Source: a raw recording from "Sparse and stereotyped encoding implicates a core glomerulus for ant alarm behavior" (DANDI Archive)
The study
The authors image the antennal lobe, the brain's first smell centre, in living clonal raider ants (Ooceraea biroi) while giving alarm pheromones, general odorants or paraffin oil (negative control). They ask how alarm pheromones are represented across glomeruli and how alike this is between individuals.

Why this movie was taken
It is one of many recordings across ants and odours, not chosen for what it shows. A worker 98-104 days into adulthood, expressing GCaMP6s in olfactory sensory neurons (ObirOrco-QF2, 15xQUAS-GCaMP6s; also carrying ie1-DsRed), received 12% 6-methyl-5-hepten-2-one, an alarm pheromone, from 2.3 to 7.3 s. Two-photon imaging of the right antennal lobe; up is lateral and right is anterior, though the picture may be rotated or mirrored. Left: fluorescence, brighter as calcium rises in the neurons' axons, with dim planes brightened. Right: rise over the first two volumes, black (0% or less) to white (+280%); falls are not shown, and movement or depth drift can cause speckle, patches or bright edges. Each frame is a maximum projection of 8 of 33 planes (35-140 µm deep, 15 µm apart), so depth is lost. 40 frames, about 1.2 s apart, 0-47.18 s; 0.385 µm per pixel. Sideways movement was cancelled; bleaching was not corrected.

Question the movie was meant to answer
Does calcium in the antennal lobe change when this odour is given, and if so where, when and for how long?

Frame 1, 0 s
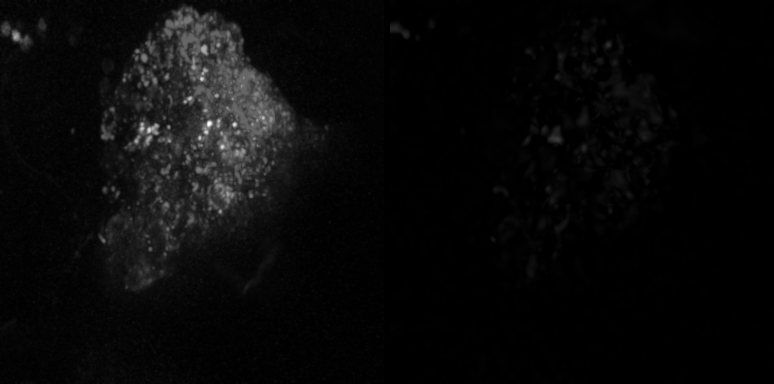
The right antennal lobe is at rest, about 2 s before the odour arrives. What glows is the incoming axons of olfactory sensory neurons, whose cell bodies lie in the antenna. These neurons use the co-receptor Orco, and GCaMP6s in them brightens as calcium rises. In insects generally, axons sharing a receptor type converge on the same glomerulus, where they excite projection neurons and local interneurons, both unlabelled here. Ants have roughly 500 glomeruli, and in this species only a small fraction responded to two other alarm pheromones (PMC11265976), so an odour can be encoded by which of them become active. When the ketone binds its receptors, spikes should reach the terminals, open calcium channels and drive transmitter release. The test is whether this alarm pheromone recruits a few glomeruli or many, and for how long.

For now the axons show only resting GCaMP6s fluorescence, densest in the anterior-lateral lobe, where no separate glomeruli stand out in the projection. The many compact grains scattered through the lobe are only about 2 µm across, too small to be whole glomeruli; they are probably clumps of axon terminals, although clumped reporter or autofluorescent granules cannot be excluded. The rise map holds only faint speckle, with no glomerulus-shaped increase, but this volume helps define the baseline, so near-zero values are partly built in.

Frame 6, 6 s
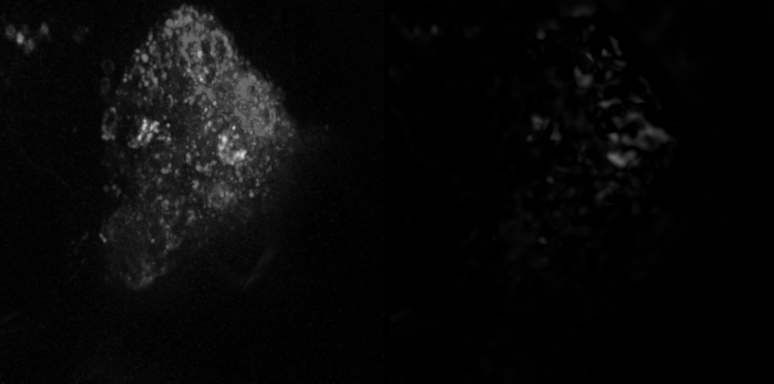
Receptor axons in a small part of the lobe have begun responding to the ketone, while most of the lobe has not clearly changed. Soon after odour onset, by 4 s, a compact patch anterior of the lobe's centre rises by about 15%, and by about 25% at 5 s. The axon cluster there brightens while the surrounding grains keep their arrangement, so calcium entering terminals as spikes arrive is the likeliest cause. A fainter, diffuse rise in the anterior-lateral lobe is less certain. This fits recruitment of one or a few glomeruli rather than many.

By 6 s the tissue has probably shifted in depth: grains vanish and the resting texture changes across the lobe. The added streaks and patches, including those at the anterior edge, therefore cannot be counted as newly recruited glomeruli. The central patch reaches about 40%, but part of that could be the shift, because it also brightened in a comparable shift at 1 s, before the odour.

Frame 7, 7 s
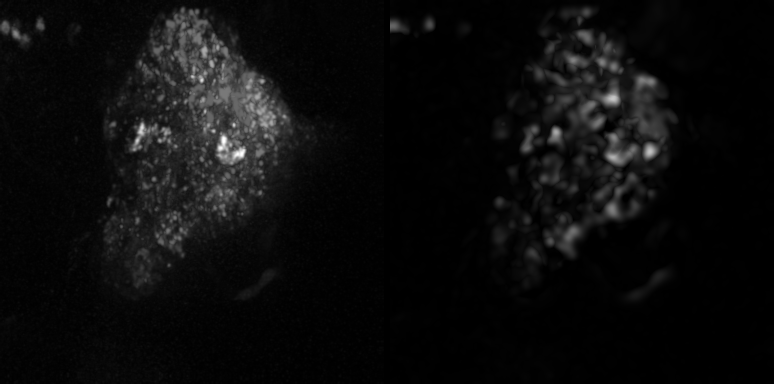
Near the end of the odour pulse, the axon cluster anterior of the lobe's centre is still the best candidate for a responding glomerulus. It is brighter and more sharply bounded than at 6 s, standing out as a compact, curved tuft, as expected if receptor axons keep firing and calcium stays high in their terminals. Part of its gain could still come from sitting better in the sampled planes.

The rise that now covers most of the lobe is probably not broad recruitment. The brain has moved again: grains are rearranged throughout, and an elongated structure outside the lobe, anterior-medial to it, also brightens, as do the separate bright bodies posterior-lateral to it. Receptor input to glomeruli would not explain those. The compact new spot just anterior of the tuft could be a second glomerulus, but this volume alone cannot show it. The ant may be moving in reaction to the alarm pheromone, although the shift at 1 s preceded the odour.

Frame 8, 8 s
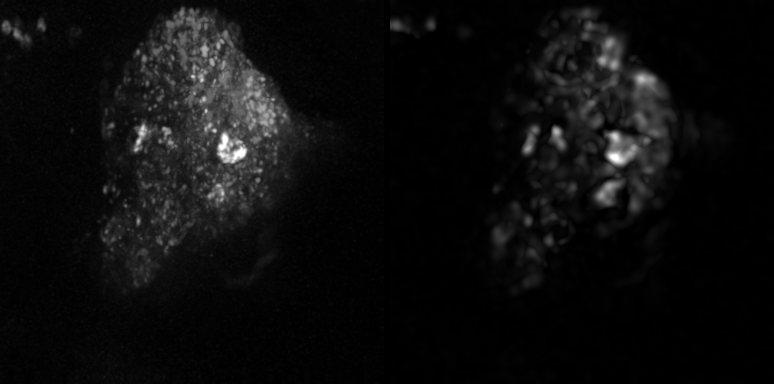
Receptor axons in the central tuft gain still more calcium about a second after the odour pulse ended, so the largest part of this response comes late in the pulse and just after it. The tuft is brighter and fuller than at 7 s, rising from about 90% to about 150% above baseline, and its medial edge reaches the limit of the rise map. Lingering odour, continued firing and GCaMP6s's slow response could each contribute; one volume cannot separate them.

The surroundings have not quietened: the speckle changes and the elongated structure outside the lobe dims, but the anterior-lateral rise strengthens, so the average rise outside the tuft is about the same. Grains rearrange again and the brain is not back at its starting depth, so depth may inflate the tuft's gain. The case for a response rests more on its early, compact onset while the brain was still.

A second compact patch now stands out just medial to the tuft, where a small axon cluster brightens, so it may be another recruited glomerulus. The sharp spot anterior of the tuft has almost gone, which weakens my suggestion that it was one. The paired posterior patches persist but coincide with already bright grains.

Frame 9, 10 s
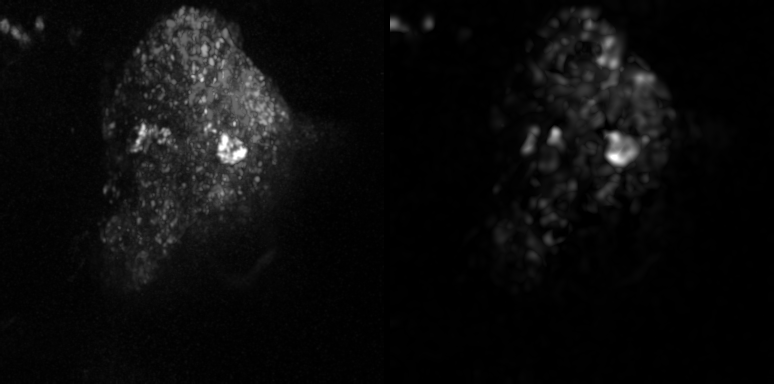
Receptor axons in the central tuft still hold high calcium more than two seconds after the odour pulse ended. The tuft keeps its shape and its average brightness while the rise around it fades somewhat, so this glomerulus-sized response is outlasting its neighbours. GCaMP6s's slow decay alone should probably have dimmed it somewhat by now. Continued firing, perhaps driven by ketone still on the antenna, is therefore more likely to contribute, although the tuft's brightest edge is at the limit of the rise map, and saturation there or in the sensor could hide a fall.

The medial patch has mostly gone within one volume, and its axon cluster is blurred into the surrounding tissue. It could be a briefly active glomerulus, but that blurring also fits loss of focus, so my case for a second recruited glomerulus is weaker. The anterior-lateral rise has dimmed too, through falling calcium or the brain settling. The paired posterior patches barely change while the grains around them keep their pattern, so this step cannot tell a response there from a depth offset that simply has not changed.

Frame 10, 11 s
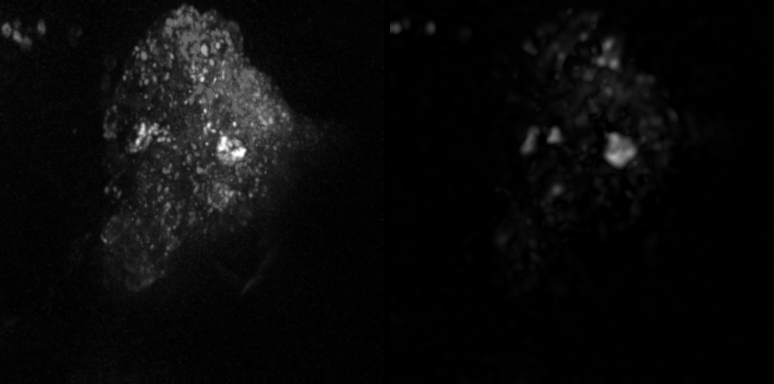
Receptor axons in the central tuft remain clearly active about 3.5 s after the odour pulse ended, although their rise drops by about a quarter, from 150% to near 110%. The rise dims most at its brightest edge but fills the same outline, so the whole glomerulus-sized terminal field is still involved. Firing that tapers as ketone leaves the antenna could do this, but the grain pattern also moves back toward its resting arrangement in the same step, so loss of a depth-related boost is at least as likely as falling calcium.

Most of the speckle and the anterior-lateral rise fade much more. That supports reading them mainly as movement, or at most weak, brief input. The brain has not fully settled: grains still differ, the elongated structure outside the lobe changes shape, and the bodies posterior-lateral to it keep some rise.

The paired posterior patches outlast the speckle but weaken too, one of them by about a third. A real response there remains possible, as does an offset of bright grains in depth.

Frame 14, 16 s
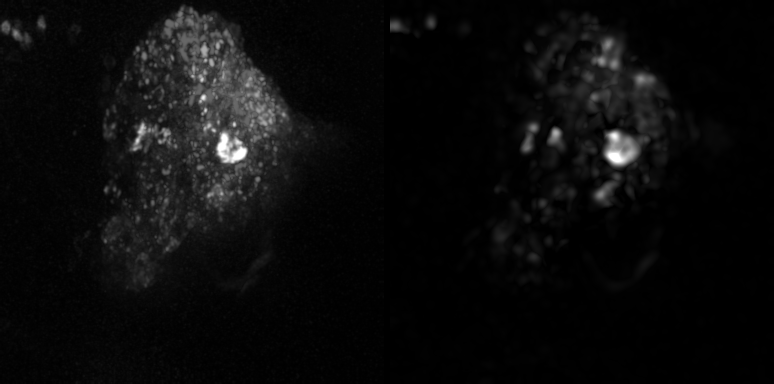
Receptor axons in the central tuft hold their calcium on a plateau rather than clearing it: the rise barely changes from 11 to 15 s, staying near 110-120% above baseline. GCaMP6s's slow decay alone should have dimmed it by now, so firing driven by ketone lingering on the antenna, or calcium slow to leave the terminals, probably sustains it. A lasting depth offset from baseline could add to it.

The tuft's sharp brightening at 16 s, almost 9 s after the odour ended, could be renewed firing, but movement is at least as likely. In the same volume the elongated structure outside the lobe changes shape and the grain pattern moves away from its resting arrangement.

The medial patch and the anterior-lateral rise appear together at 13 s, fade at 15 s and return at 16 s. That pattern suggests axons moving in and out of the sampled planes, although a truly active medial glomerulus could also be sampled intermittently.

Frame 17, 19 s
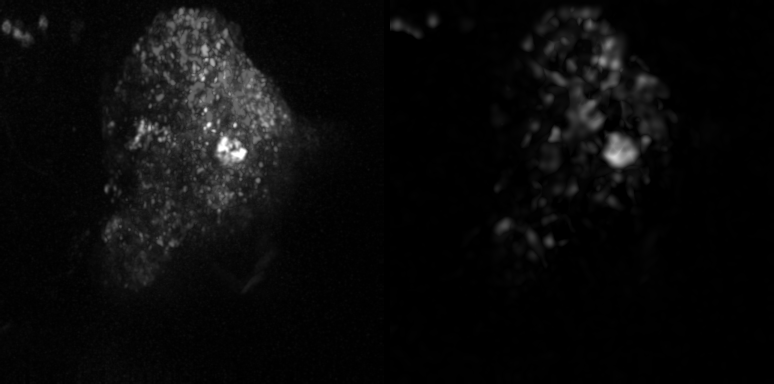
Receptor axons in the central tuft are still well above baseline nearly 12 s after the odour pulse ended, so this glomerulus-sized response far outlasts the stimulus. The brightening at 16 s holds through 18 s. By 19 s the rise is clearly weaker, most at the tuft's medial edge, but it fills the same outline. Calcium could at last be clearing as firing tapers, but the brain also shifts a little in this step: the elongated structure outside the lobe changes form and loses its rise, and the anterior-lateral rise weakens too. The gain at 16 s and this drop may therefore both be partly changes in depth.

The medial patch weakens at 18 s and has nearly gone by 19 s, while a diffuse patch posterior-lateral to the tuft strengthens from 17 to 19 s. This exchange, so long after the odour, fits different axons entering the sampled planes better than late recruitment, though movement in these steps is modest. The paired posterior patches fade as well, which leaves little support for a lasting response there.

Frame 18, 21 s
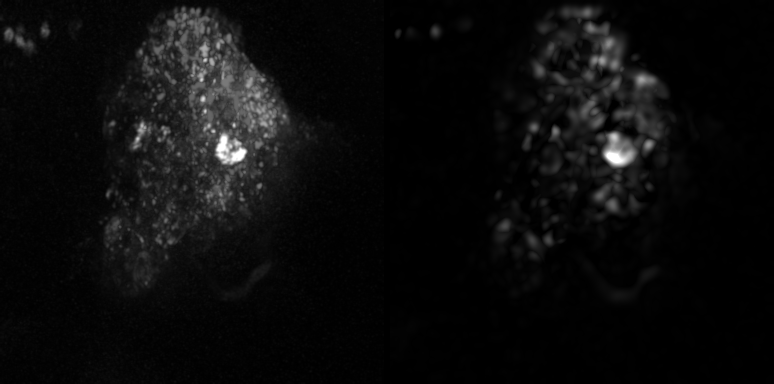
Receptor axons in the central tuft remain strongly loaded with calcium more than 13 s after the odour pulse ended. The rise regains strength, most at the same medial edge that weakened at 19 s, so the clearing I suggested then is not supported.

Renewed firing is possible, but movement explains this rebound better. The elongated structure outside the lobe bends into a new shape and regains its rise as the tuft brightens, having lost it as the tuft dimmed. Receptor input would not drive both, so these short swings probably reflect which part of the terminal field is sampled, on top of a sustained response whose true time course is hidden.

Other regions also follow the shift: weak patches return medial to the tuft, the anterior-lateral rise strengthens, and a compact spot appears just anterior of the tuft in this one step. The posterior-lateral patch changes form but keeps its strength, so it is the one weak rise that does not swing with this movement. Grains rearrange throughout, so none is yet good evidence of another recruited glomerulus.

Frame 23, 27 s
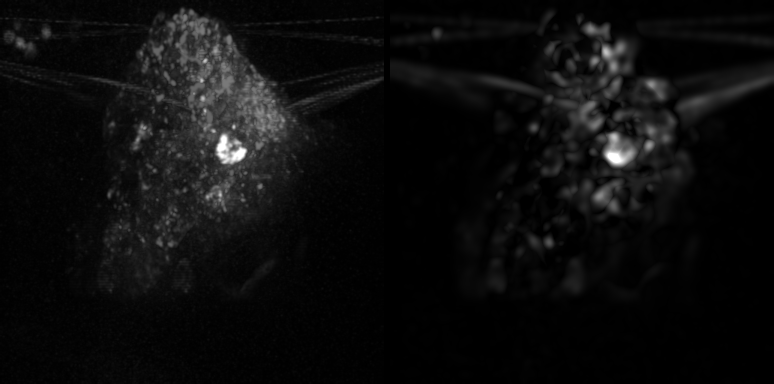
Receptor axons in the central tuft keep their calcium high about 19 s after the odour pulse ended. From 21 to 25 s the rise hardly changes in strength or outline, although the elongated structure outside the lobe keeps changing shape. Its brightest edge is at the limit of the rise map, where swings would not show, but its dimmer middle also stays near 140-150%. That makes a sustained response more convincing. Firing prolonged by lingering ketone or slow calcium clearance could sustain it; a lasting depth offset could still inflate it.

The medial patch is clear at 22 s, weakens from 23 to 25 s and returns at 27 s, when the elongated structure again looks short and straight. It therefore probably tracks brain position, not bursts of receptor input. The small spot anterior of the tuft and the curved posterior-lateral patch persist throughout. Either could be weakly active, but the spot arrived in one step with a shift of the brain, so both may last only because the brain has stayed displaced.

At 27 s the brain probably jerks during the scan: streaks fan beyond the lobe and its medial tissue smears, so new rises there are not calcium.

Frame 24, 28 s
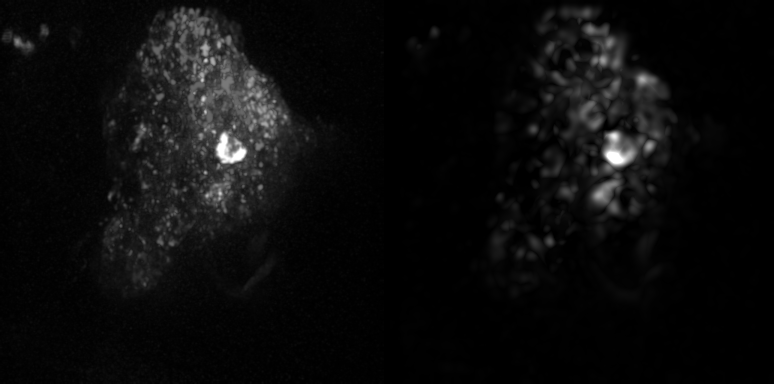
Receptor axons in the central tuft still hold high calcium about 21 s after the odour pulse ended. The rise keeps its outline and is at least as strong as at 27 s, even though the brain has just jerked and settled: the streaks beyond the lobe are gone and the medial grains are sharp again. That the tuft looks alike in both volumes supports a sustained response in one glomerulus rather than a product of the jerk. Its axons now show clearly as a curved rim around a dimmer core. In honeybees, axons of olfactory receptor neurons in basiconic sensilla branch mainly in the outer region of each glomerulus (PMC4148592), so this may be similar, although the projection hides depth.

The spot just anterior of the tuft stays compact and bright, but the brain is still far from its starting arrangement, so this does not yet favour a second glomerulus. The medial patch strengthens rather than fading, so the jerk did not create it, but the elongated structure outside the lobe remains short and straight, so brain position still explains the patch best.

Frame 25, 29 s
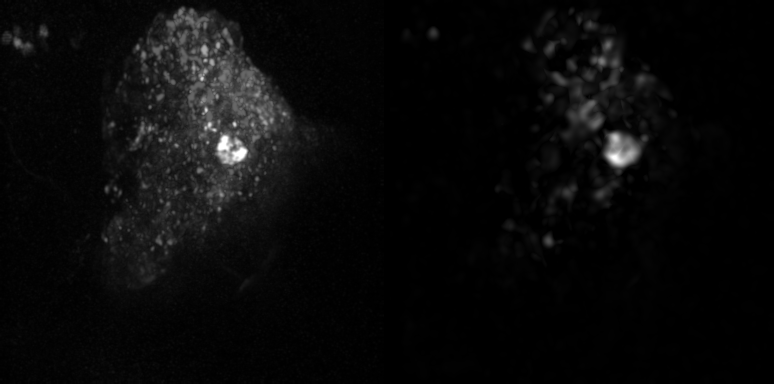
Receptor axons in the central tuft still carry high calcium about 22 s after the odour pulse ended, although the rise dims, most at its brightest medial edge. It fills the same outline while most weak rises around it fade, so the sustained response in one glomerulus stands out more clearly. Some calcium may be clearing, but the brain also shifts: grains rearrange back toward their resting pattern and the elongated structure outside the lobe thins. Depth could therefore explain the dimming, as it probably did at 19 s.

The tuft's axons now look like a clump with several bright parts, so the rim-and-core arrangement I suggested at 28 s depends on which planes are sampled and is less secure.

The spot just anterior of the tuft shrinks to a faint remnant and the medial patch largely fades, weakening both as recruited glomeruli. The curved patch posterior-lateral to the tuft barely weakens, having persisted since 18 s, so it is now the best candidate for a second, weaker response, though a lasting depth offset could still produce it.

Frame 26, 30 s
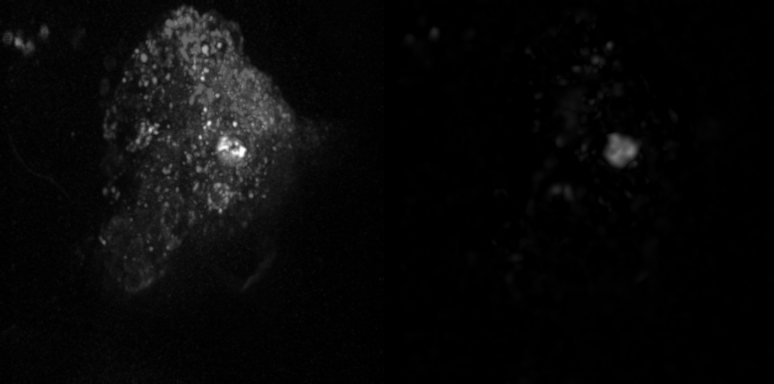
Receptor axons in the central tuft still hold raised calcium, nearly double their resting signal, about 23 s after the odour pulse ended. The rise has weakened clearly within the same outline, more than halving at the tuft's medial and lateral edges but much less in its middle, while nearly all the scattered rises have gone. The brain has probably settled close to its starting depth, so this is one of the cleaner views of the response: one glomerulus-sized terminal field, about 10 µm across, stays active after the movement-related rises disappear. A lasting depth offset is therefore a weaker explanation for the tuft. The uneven dimming, as grains rearrange again, suggests loss of a depth-related boost, although part may be clearance.

The medial axon cluster is now sharply visible yet shows almost no rise, which argues against its being a lastingly active glomerulus. The posterior-lateral patch and the spot anterior of the tuft have also nearly vanished, so neither is well supported. Only a faint paired patch remains posterior-medial to the tuft. The lobe outside the tuft is about a tenth dimmer than soon after the start; because falls are not shown, bleaching could hide weak responses.

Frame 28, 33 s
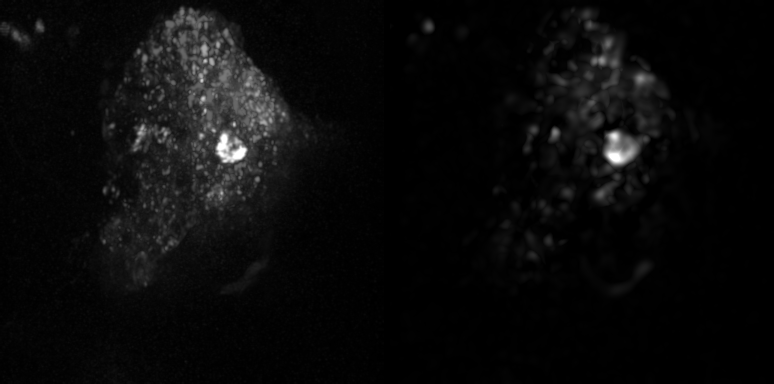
Receptor axons in the central tuft still carry high calcium about 25 s after the odour pulse ended, so the weakening at 30 s was not the start of steady clearance. The rise recovers by about a third at 31 s, then jumps at 33 s, most at the tuft's medial edge and at a smaller spot on its lateral side.

Renewed firing is possible, particularly at 31 s when little else rises, but the jump at 33 s is probably mostly movement: in the same volume grains rearrange across the lobe and the elongated structure outside it broadens and gains a rise. The 30 and 31 s volumes, with few movement-related rises, are therefore a better guide to the calcium level: about 90-120% above baseline, lower than the peaks but similar to the level at 11-15 s, and clearly sustained in one glomerulus-sized terminal field.

The medial patch, the curved posterior-lateral patch and the anterior-lateral rise all strengthen with this shift, after being weak or absent at 30 s. Their repeated dependence on brain position further weakens the case for additional recruited glomeruli.

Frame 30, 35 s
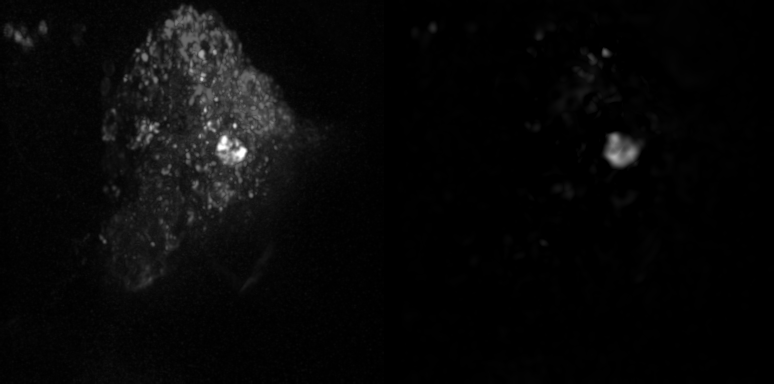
Receptor axons in the central tuft still hold raised calcium about 28 s after the odour pulse ended. Their rise slips slightly at 34 s, then drops clearly and fairly evenly at 35 s, keeping the same compact outline. In that same step nearly all the weaker rises vanish, the grains rearrange and the elongated structure outside the lobe thins and loses its rise, so the brain has probably moved back toward its baseline depth, though less completely than at 30 s. Much of the drop is therefore probably loss of a depth-related boost, although some calcium may also be clearing. At about 110% above baseline the tuft is as active as at 11-15 s and 31 s, so calcium shows no clear net decline over more than 20 s.

That the tuft alone survives a second such settling strengthens the case for one glomerulus with lasting receptor input or slow calcium clearance. The medial patch weakens first, at 34 s, and the anterior-lateral rise and the curved posterior-lateral patch vanish by 35 s. Neither they nor the medial patch behave like another persistently active glomerulus, though weak or brief responses could still be missed.

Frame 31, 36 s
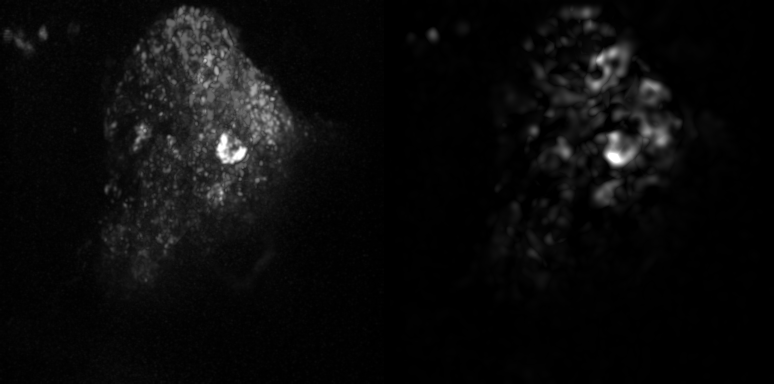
Receptor axons in the central tuft still hold high calcium about 29 s after the odour pulse ended, but the sudden gain over 35 s is probably mostly another change in depth. The tuft brightens unevenly, most at its medial edge, while grains rearrange across the lobe, its posterior-medial end loses sharpness and the elongated structure outside it broadens. Renewed firing cannot be excluded, but would not explain those changes.

The tuft's axons again form a curved rim around a dimmer core, so the arrangement I doubted at 29 s regains some support as a real layout that only some depths reveal.

Several rises in the anterior and lateral lobe now look like rings or loops of glomerular size. These are probably the axon-rich rims of other glomeruli entering the sampled planes at resting calcium: they appear together within one volume, long after the odour, and the medial patch returns with them. Late recruitment is possible but less likely; glomerular shape alone is therefore not evidence of a response here.

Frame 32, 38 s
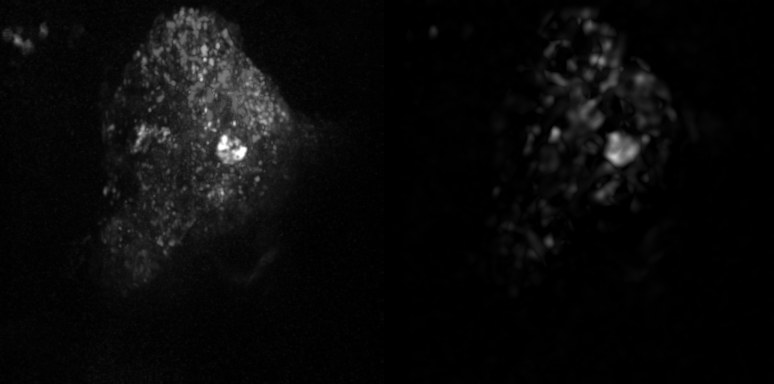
Receptor axons in the central tuft still hold raised calcium about 31 s after the odour pulse ended. The rise loses the intense medial edge it gained at 36 s but now fills the tuft more evenly within much the same outline. The raw signal agrees: its axons change from a rim around a dark core to several bright clumps that fill the core. A redistribution like this within one volume fits a different depth through the same terminal field better than some axons falling silent while others start firing. The rim view therefore remains dependent on depth.

The ring-shaped rises in the anterior and lateral lobe break into spots and diffuse patches as grains rearrange, which supports reading them as glomerular rims passing through the sampled planes. The curved patch posterior-lateral to the tuft returns while the medial patch weakens, an exchange like that at 19 s, so neither gains support as a recruited glomerulus.

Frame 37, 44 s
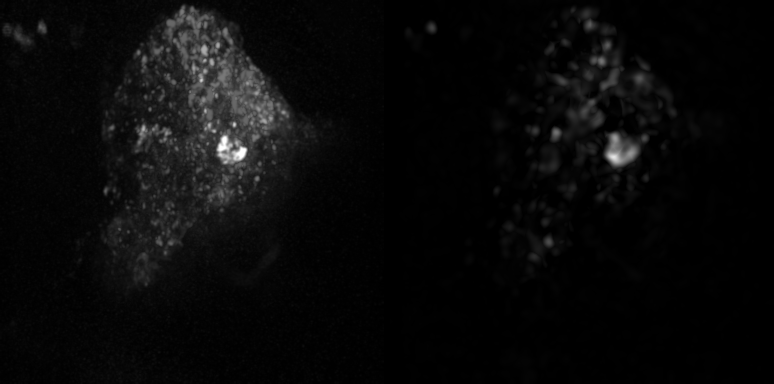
Receptor axons in the central tuft still hold raised calcium more than 36 s after the odour pulse ended, and this level shows no net decline since 38 s. In between, the rise grows by about a third to a peak at 41 s, strongest at the medial edge, then drops at 42 s and ends close to where it began. The grains largely keep their pattern while the tuft brightens, so a modest renewal of firing is harder to dismiss here than at 33 or 36 s. A slow change of depth remains possible: the anterior-lateral rise also swells, peaking a volume earlier, the medial patch strengthens by 41 s and has broken up by 44 s, and the tuft's core dims relative to its rim. The elongated structure outside the lobe has almost no rise when the tuft peaks, so the coupling I relied on at 21 s is not consistent.

By 44 s most weak rises have dimmed but the tuft keeps its 38 s level, which again supports one lastingly active glomerulus. The curved posterior-lateral patch and a posterior spot over bright grains also persist faintly, so a weak response or a lasting offset remains possible there.

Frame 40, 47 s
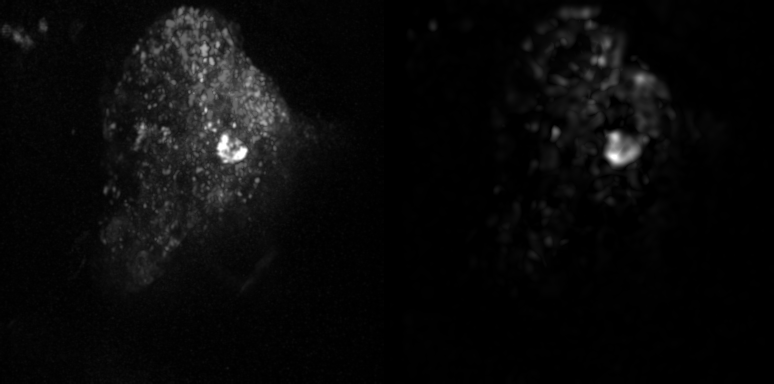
Receptor axons in the central tuft still hold raised calcium when recording ends, about 40 s after the odour pulse, so this response never visibly returns to baseline. It slips slightly at 45 s, falls at 46 s to about 85% above baseline, almost entirely at its medial edge, then rebounds at 47 s to nearly 150%, again most at that edge, as its axons form a rim around a dimmer core. The anterior-lateral rise dips and recovers with it, and the grains are closest to their resting pattern at 46 s, so alternation between depths explains this swing better than firing that stops and restarts. The cleaner volumes ran near 110% at 35 s and 85% at 46 s, so some slow clearance is possible. The curved posterior-lateral patch weakens after 44 s and does not swing with the tuft; the posterior spot also fades, weakening both as responses.

Overall, the ketone is best explained as recruiting one glomerulus-sized terminal field soon after onset. Lingering ketone, prolonged firing or slow calcium clearance could sustain it; a residual depth offset may exaggerate its size. Its full duration is unknown, and weak or brief responses elsewhere could be hidden by movement.

